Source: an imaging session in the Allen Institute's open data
# Between the pictures: deep visual cortex cells that fire when the screen is blank

When a mouse watches a picture flash on and off, the obvious place to look for it in the brain is among the cells that fire while it is on. In one patch of deep primary visual cortex, 34 of 92 excitatory neurons did that. Another 13 kept the opposite schedule. They usually fell quiet when a picture appeared, became active in the grey interval after it, and were quietened again by the next flash. How strongly they fired depended on which picture had just vanished. When one picture was repeated for tens of seconds, a few of them grew much more active, while the ordinary visual cells as a group weakened.

Both groups also rose and fell with the animal's movement. This mouse sprinted, stopped to lick, and sprinted again about every four seconds, and at a stop the cells lost about half or more of their response. The same habit probably explains many of her apparent failures to see, and most of her rewards.

## The circuit and the experiment

Primary visual cortex receives signals from the eye by way of the thalamus. Its excitatory neurons respond to particular patterns in small parts of the visual field, and local inhibitory neurons govern when and how strongly they do so. The cells described here lay 375 µm below the surface, probably in upper layer 5, a layer that sends cortical output to other cortical areas and to structures deeper in the brain. The layer is inferred from depth alone.

The neurons made the calcium indicator GCaMP6f, which brightens when they fire, and were imaged 31 times a second in a 140-day-old female running on a disc. For an hour, a photograph appeared for 0.25 s, followed by 0.5 s of grey. It repeated until it was swapped for another from a set of eight, and a lick between 0.15 and 0.75 s after the swap earned water. About one flash in 25 was left out. The mouse had been trained on different pictures and had seen these in three earlier sessions. Five minutes of grey screen came before and after the task, and the session ended with ten showings of a 30-second film.

Licking too early postponed the swap, and this mouse did so on 599 of 778 trials. She thereby created an experiment on prolonged repetition: a typical picture stayed for about 20 flashes, and one stayed for nearly two and a half minutes.

The cells' fluorescence responses below are corrected for the glow of surrounding fibres and for sideways movement of the brain. Everything measured comes from this one session.

## Flash cells and gap cells take turns

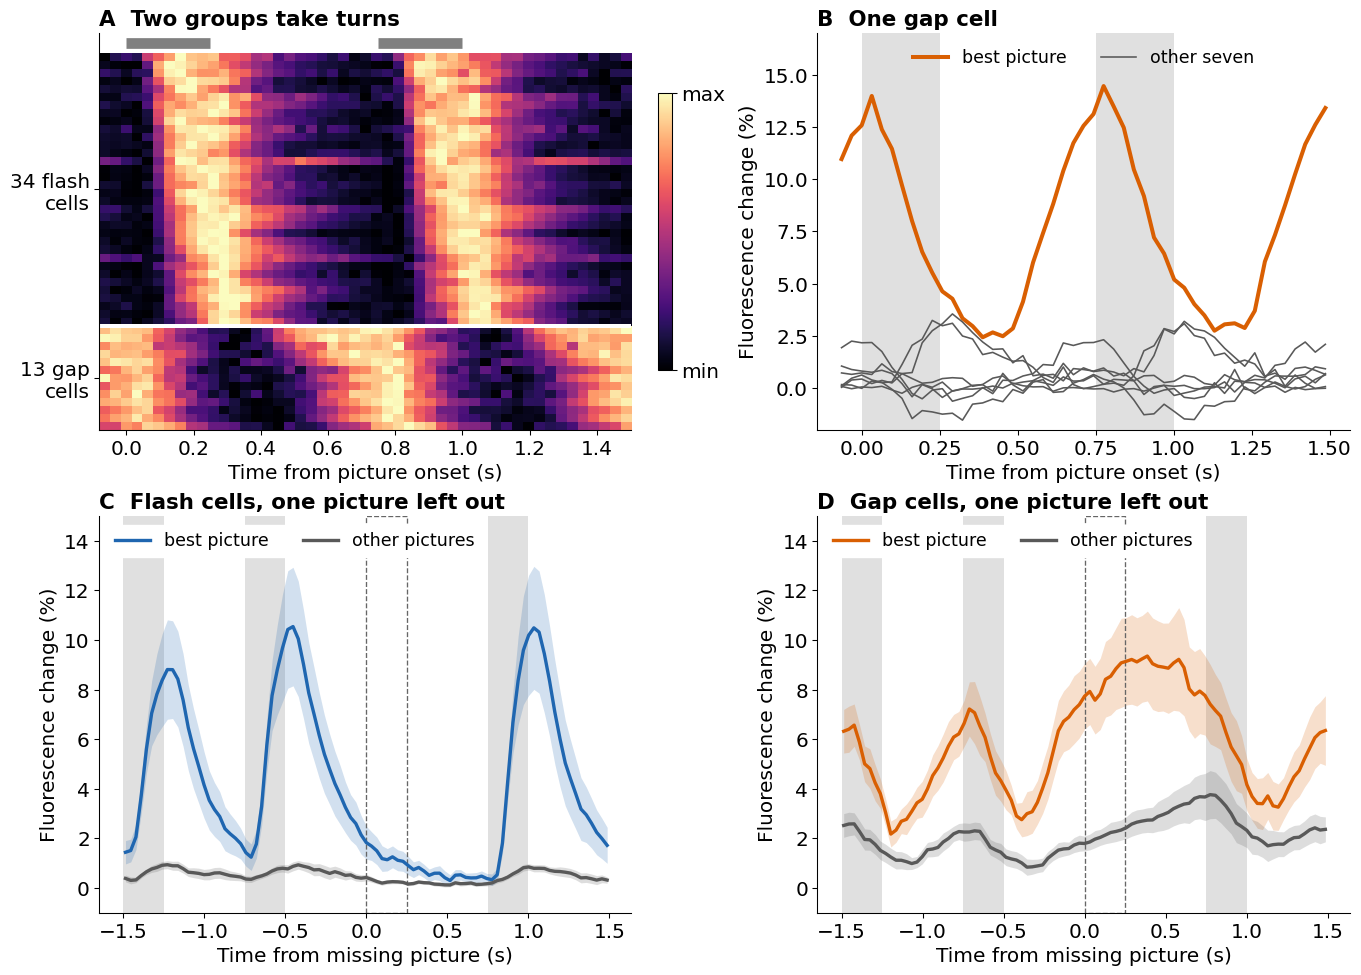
*Grey bars mark pictures and the dashed box marks an omitted one. A shows each cell's average response to its best picture. B shows a particularly selective gap cell. C and D show group averages with standard errors.*

The 34 "flash cells" (37%) were fast and narrowly tuned. They reached half their peak a median of 0.12 s after picture onset. Twenty-four responded clearly to only one of the eight pictures, and a typical cell's response to the other seven averaged 4% of its best. From a single flash, the population identified the picture 90% of the time, where guessing would give 12.5%.

The 13 "gap cells" (14%) reached half their peak a median of 0.33 s after the picture had gone, with a range of 0.20 to 0.44 s. That is slow for a simple response to the picture turning off. Most were still brightening when the next picture arrived, and they began to dim about 60 ms into it. They lay scattered among the flash cells, and no two were similar enough in their activity to be one cell counted twice. The division was not absolute. At least two gap cells, including the one in B, also responded during a different picture, and two flash cells rose in the gap after pictures that did not drive them.

The picture actively cut the gap cells off. Their firing, estimated from calcium events, was about 90% lower during a flash than at the same moment in the cycle when the flash was omitted. As a group they were also the busiest when nothing was being shown, supplying 45% of all activity during the long grey periods, half of that from two cells.

The likely mechanism is a difference in the balance of excitation and inhibition. Any picture recruits local inhibitory neurons. A flash cell overcomes them only when the picture fits it closely. A gap cell seems to sit near its firing threshold at rest, so inhibition shows up as a pause and its withdrawal as renewed firing. Inhibitory neurons were not recorded, so this is an inference.

## The gap carries a trace of the last picture

Gap cells did more than resume their resting activity. All 13 depended on which picture was being repeated, although they were less selective than flash cells: the other pictures produced about 30% of the rise seen after the best one. After its best picture, 12 of the 13 cells fired more than on a steady grey screen, and the group fired about four times as much. After the other pictures it returned only to about its resting level.

At the end of a single gap, these 13 cells identified the preceding picture 43% of the time. Shuffled picture labels rarely gave more than 16%, and the mouse's speed, pupil, gaze and brain movement together gave 16%. Flash cells did as well at that moment (50%), but mostly through the indicator's afterglow. Counting only fresh calcium events in the gap, the 34 flash cells managed 16% and the 13 gap cells 25%.

The 192 omitted flashes stretched the gap to 1.25 s. Flash cells showed no response to the missing picture, even when it was their favourite. Seven gap cells kept climbing, mainly after their weaker pictures, and the other six levelled off or declined. In the last quarter second of this long gap, the group still identified the picture 32% of the time. The trace was fading, however. By then fresh events were no longer reliably more common after the best picture than after the others.

In the upper layers during this task, ramping between flashes is typical of VIP inhibitory neurons viewing familiar pictures and is rare among excitatory cells (Garrett et al., 2020, eLife). Here one excitatory cell in seven did it, with pictures only a few sessions old. Depth may be the reason. Electrode recordings in the same task found that such cells include excitatory neurons, have high resting rates and are more common in deep layers (Nitzan and Buzsáki, 2025, Science Advances). That study found no reliable picture preference in them, so the selectivity is the unexpected part here.

Gap activity need not be a prediction of the next flash. A picture that inhibits a cell especially strongly could leave an especially strong rebound. Brief gratings are known to evoke a delayed, orientation-selective reactivation of mouse visual cortex (Funayama et al., 2015, PLoS Biology), although that study saw no clear late field potential with flashes longer than 0.2 s. Nor is there evidence that this mouse used the trace. Gap activity just before a swap was nearly identical on rewarded and missed trials, and it did not predict the size of the flash cells' response to the swap.

## Repetition weakens many flash cells and strengthens a few gap cells

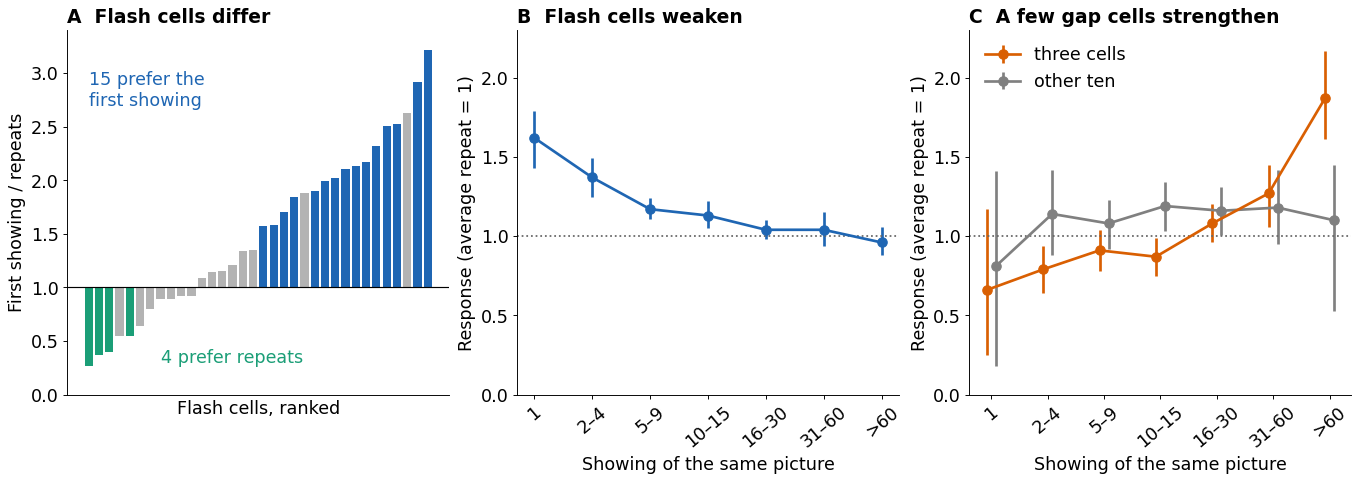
*A compares each flash cell's response to a newly swapped picture with its response to repeats. Coloured cells differ reliably after allowing for running speed. C separates the three gap cells that grew most from the rest. B and C include only moments of running, and bars are 95% confidence intervals.*

Together, flash cells responded 1.45 times as strongly to a picture's first showing as to its repeats, or 1.33 times after allowing for the glow left by the previous flash. Calcium events, which register only the larger responses and so magnify differences, increased 3.6-fold. The surrounding mesh of axons and dendrites responded 2.3 times as strongly.

Adaptation then continued for several seconds. While the mouse ran, the response went from 1.6 times the average repeat on the first showing to 1.4 on showings two to four, 1.2 on showings five to nine, and about 1.0 after the fifteenth. A single omitted flash allowed partial recovery, raising the next response by 23%, some of it because the earlier glow had faded. This fits the proposal that depressing synapses hold the short-term memory for this task, so that a new picture stands out by arriving through rested connections (Hu et al., 2021, PLoS Computational Biology).

The average conceals a split. Fifteen flash cells reliably preferred the first showing, typically by a factor of two. Four did the reverse, giving only 27% to 55% of their usual response to it and growing over the next few flashes. Opposite forms of adaptation are known in this cortex and have been traced to different inhibitory inputs (Heintz et al., 2022, Nature Communications). These four may be held back by a burst of inhibition accompanying a new picture.

Gap cells changed far more slowly. During running, their summed response stayed near its average through the first 15 showings. It reached 1.2 times that between showings 31 and 60, and about 1.5 in the 13 runs of repeats that lasted longer, beyond 45 seconds of the same picture. The growth appeared within 19 of the 25 longest runs, where the median response rose from 0.92 early to 1.26 late. Speed, pupil size, time in the session and time since the last reward did not account for it.

Three strongly responding cells supplied most of this growth. Their response doubled, from 0.9 to 1.9 of its average, while the other ten together stayed near 1.1.

The build-up did not carry over to the next picture. Gap cells averaged 1.42 late in long runs and were back at 0.93 in the flashes after the swap. A few of them therefore reflect both which picture is present and roughly how long it has been repeating. One guess is that they express something like a cortical afterimage. As the inputs that suppress them tire, the blank screen drives them more strongly.

## A brief stop turns both groups down

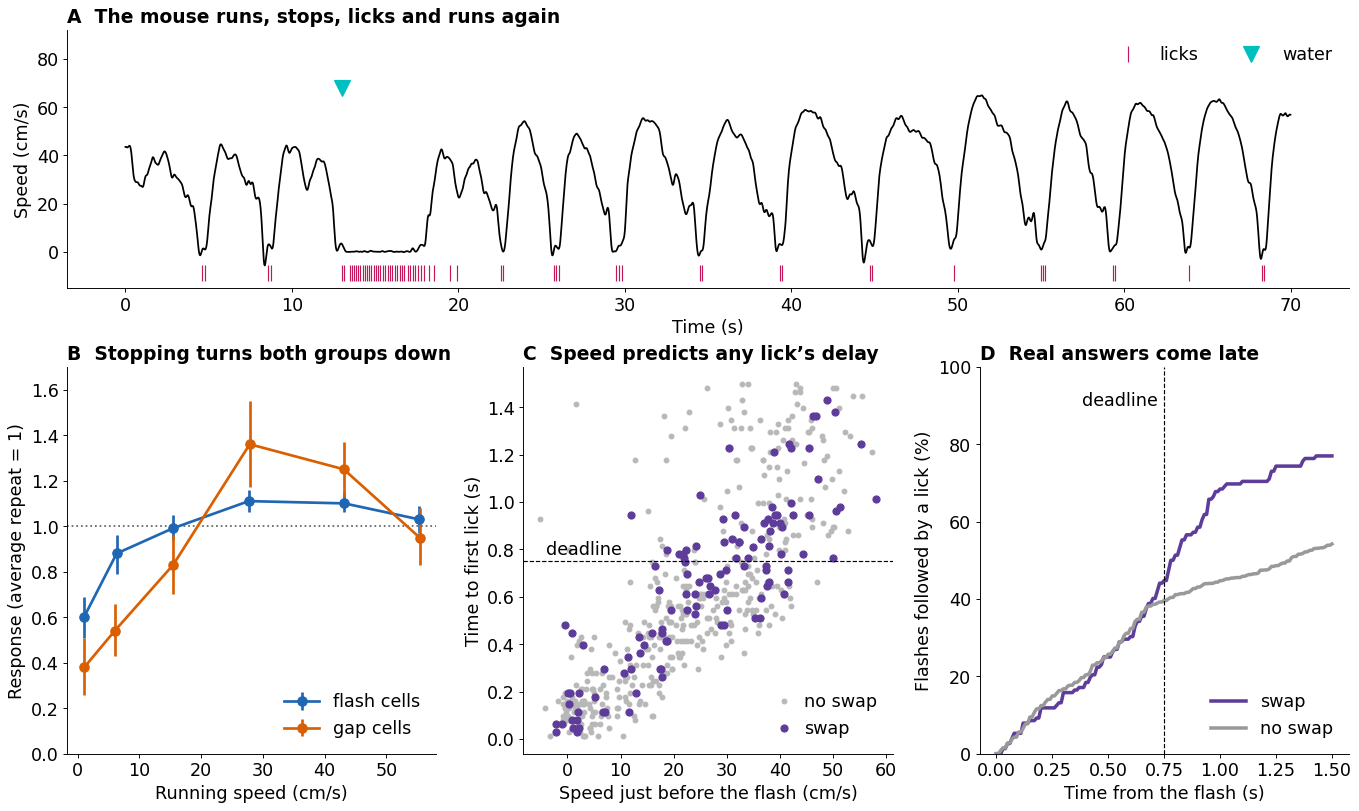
*A shows 70 seconds of the task. B shows responses to repeated pictures away from rewards, with 95% confidence intervals. C and D compare licks after swaps with licks after ordinary repeats matched for speed, braking and time since the last lick. Each point in C is one flash followed by a lick within 1.5 s.*

The mouse averaged 31 cm/s and began a bout of licking at a median interval of 4.4 s, usually braking almost to a halt. When she was stationary, flash cells gave 51% of their running response and gap cells only 31%. The effect levelled off at about 25 cm/s, and doubling her speed from there brought no further gain.

The change was quick. Flash responses were near normal half a second before an unrewarded lick, fell to 57% of average in the last third of a second before it, and had recovered half a second afterwards. Visual responses in this patch thus dipped and recovered hundreds of times in the hour.

Drinking produced the longest dips. For the three flashes after a reward, 33 of 34 flash cells responded less than they did after an unrewarded swap, and identification of the picture fell from 91% to 66%. This resembles a reward signal, but unrewarded stops had nearly the same effect. Flash responses were 0.47 of average while drinking and 0.57 in other stops, and gap responses were 0.39 and 0.32. Stopping also explained much of an apparent silencing of gap cells just after a swap.

The brain shifted by about 3 µm at each stop, which made some cells look brighter and others dimmer. Both kinds lost the same share of their visual response, so the shift is unlikely to be the cause. Gaze barely moved, and the pupil narrowed by only 2%. During running, flash responses were the same whether the pupil was relatively small or large.

Locomotion is well known to amplify responses in visual cortex. A common account is that VIP neurons inhibit other inhibitory cells and so release excitatory ones, although that account is incomplete during visual stimulation (Pakan et al., 2016, eLife). In this session the effect came and went within about a second and had a strong hold on activity between pictures. Nearly every stop in the task included licking, so the two cannot be separated here.

## Many missed changes reached the cortex and the legs

By the task's score, the mouse was guessing. She was rewarded on 62 of 152 swaps (41%) and licked in time on 9 of 22 sham swaps (also 41%). Yet her flash cells signalled the missed swaps about as well as the rewarded ones, at 1.49 and 1.37 times their response to repeats.

She often did react, but late. Of the 90 misses, 52 were followed by a lick between the deadline and 1.5 s, and on those trials she braked from 37 to 4 cm/s. Among swaps still unanswered at the deadline, 59% drew such a lick, against 25% of ordinary repeats at the same point in her rhythm of running and licking.

Most of her rewards, by contrast, were probably lucky. She licked in time after 37% of those matched repeats, nearly as often as after real swaps. She earned water on 74% of swaps that found her below 20 cm/s and on 8% of those that found her above 40 cm/s, but the matched repeats gave 70% and 3%. A slow mouse was usually one already braking for a habitual guess.

Her speed predicted the delay to any lick, with a rank correlation of 0.83 after swaps and 0.82 after ordinary repeats, among licks within 1.5 s. She apparently needed to stop before she could lick. The running that went with strong cortical responses thus probably also made her real answers too slow to count.

Flash cells responded more before a late answer than before none, at 1.7 against 1.3 times their response to repeats. She answered some pictures more readily than others, however, and for a given picture the difference was not reliable. Whether these cells influenced her decision remains open.

## The film recruits cells the pictures missed

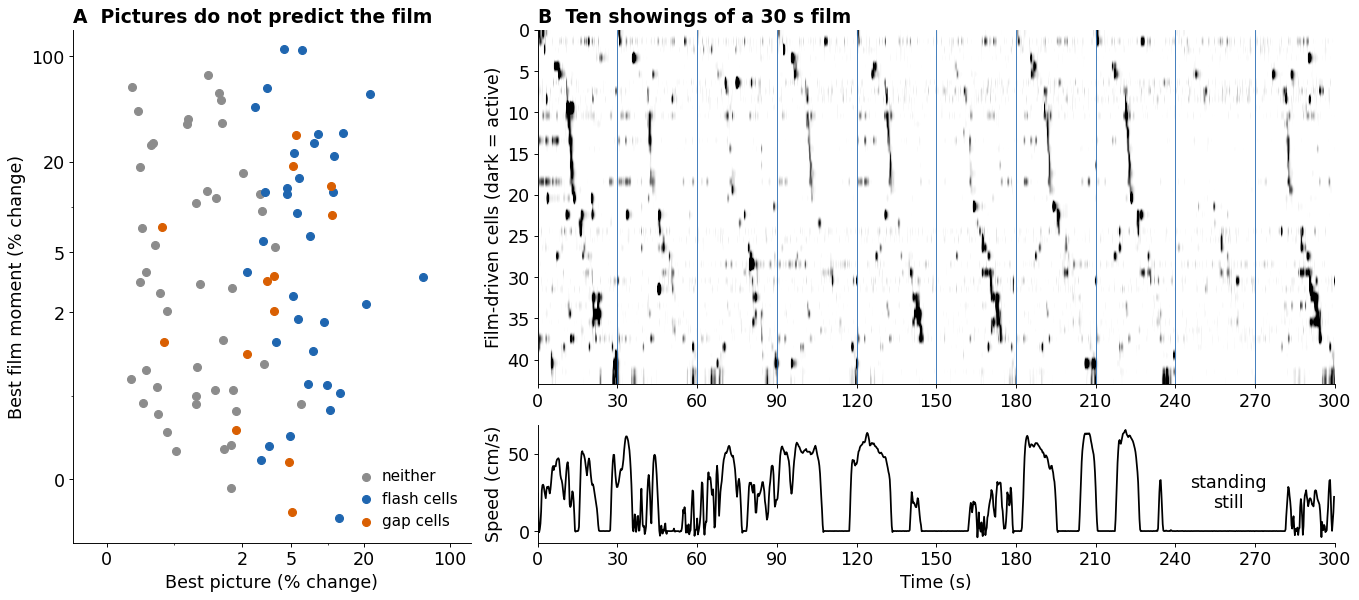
*A compares each cell's response to its best picture with its response to its best quarter second of film, on compressed scales. In B, cells are ordered by their preferred moment and blue lines separate the showings.*

Forty-five cells belonged to neither group, although 11 of them had small, reliable responses to a picture. Many were simply waiting for another stimulus. Twenty of the 45 brightened by more than 5% at a preferred moment of the film, judged on showings other than those used to find that moment. In all, 21 cells exceeded 20% for the film, against three for their best picture. Total activity was 2.6 times that during the task.

A cell's response to the pictures said nothing about its response to the film (rank correlation 0.03). The film offers motion and many more patterns, and each moment recurs only every 30 seconds. Narrowly tuned, adapting cells therefore have far more chances to fire.

Movement mattered even more here, when the mouse hardly licked. Of 43 film-driven cells, 39 responded more when their preferred moment found her running, and the median response was at least five times as large. She stood still for the whole ninth showing, and activity fell to 26% of that in the other nine. It returned when she moved again during the tenth. Her pupil also shrank and her gaze shifted in these longer rests, so lower arousal and a displaced retinal image probably contributed.

## Preferences hold over the hour

Thirty of the 34 flash cells preferred the same picture in the first and last 20 minutes, and the median cell's late response was 1.04 times its early one. Four cells weakened reliably and one strengthened threefold. The adaptation built up by repetition therefore largely wore off between a picture's appearances.

The background was less stable. The response of the surrounding fibres fell by a third from the first quarter of the task to the last, while the flash cells' summed response fell by about a tenth. Activity on the grey screen was 1.8 times as high after the task as before it, rising in 58 cells and falling in 21. Over the task the pupil widened by 11%, the field of view slid about 25 µm sideways and the focus may have crept, so these slow changes cannot be credited to learning.

In this mouse, then, a repeated picture left two marks on deep visual cortex: a weaker response to the picture itself, and a picture-specific response in the blank that followed, which in a few cells grew with repetition. Whether the second is a rebound from inhibition or a learned expectation remains open. Varying the length of the gap would help to decide, because a rebound should stay tied to the end of the last picture while an expectation should shift toward the arrival of the next.

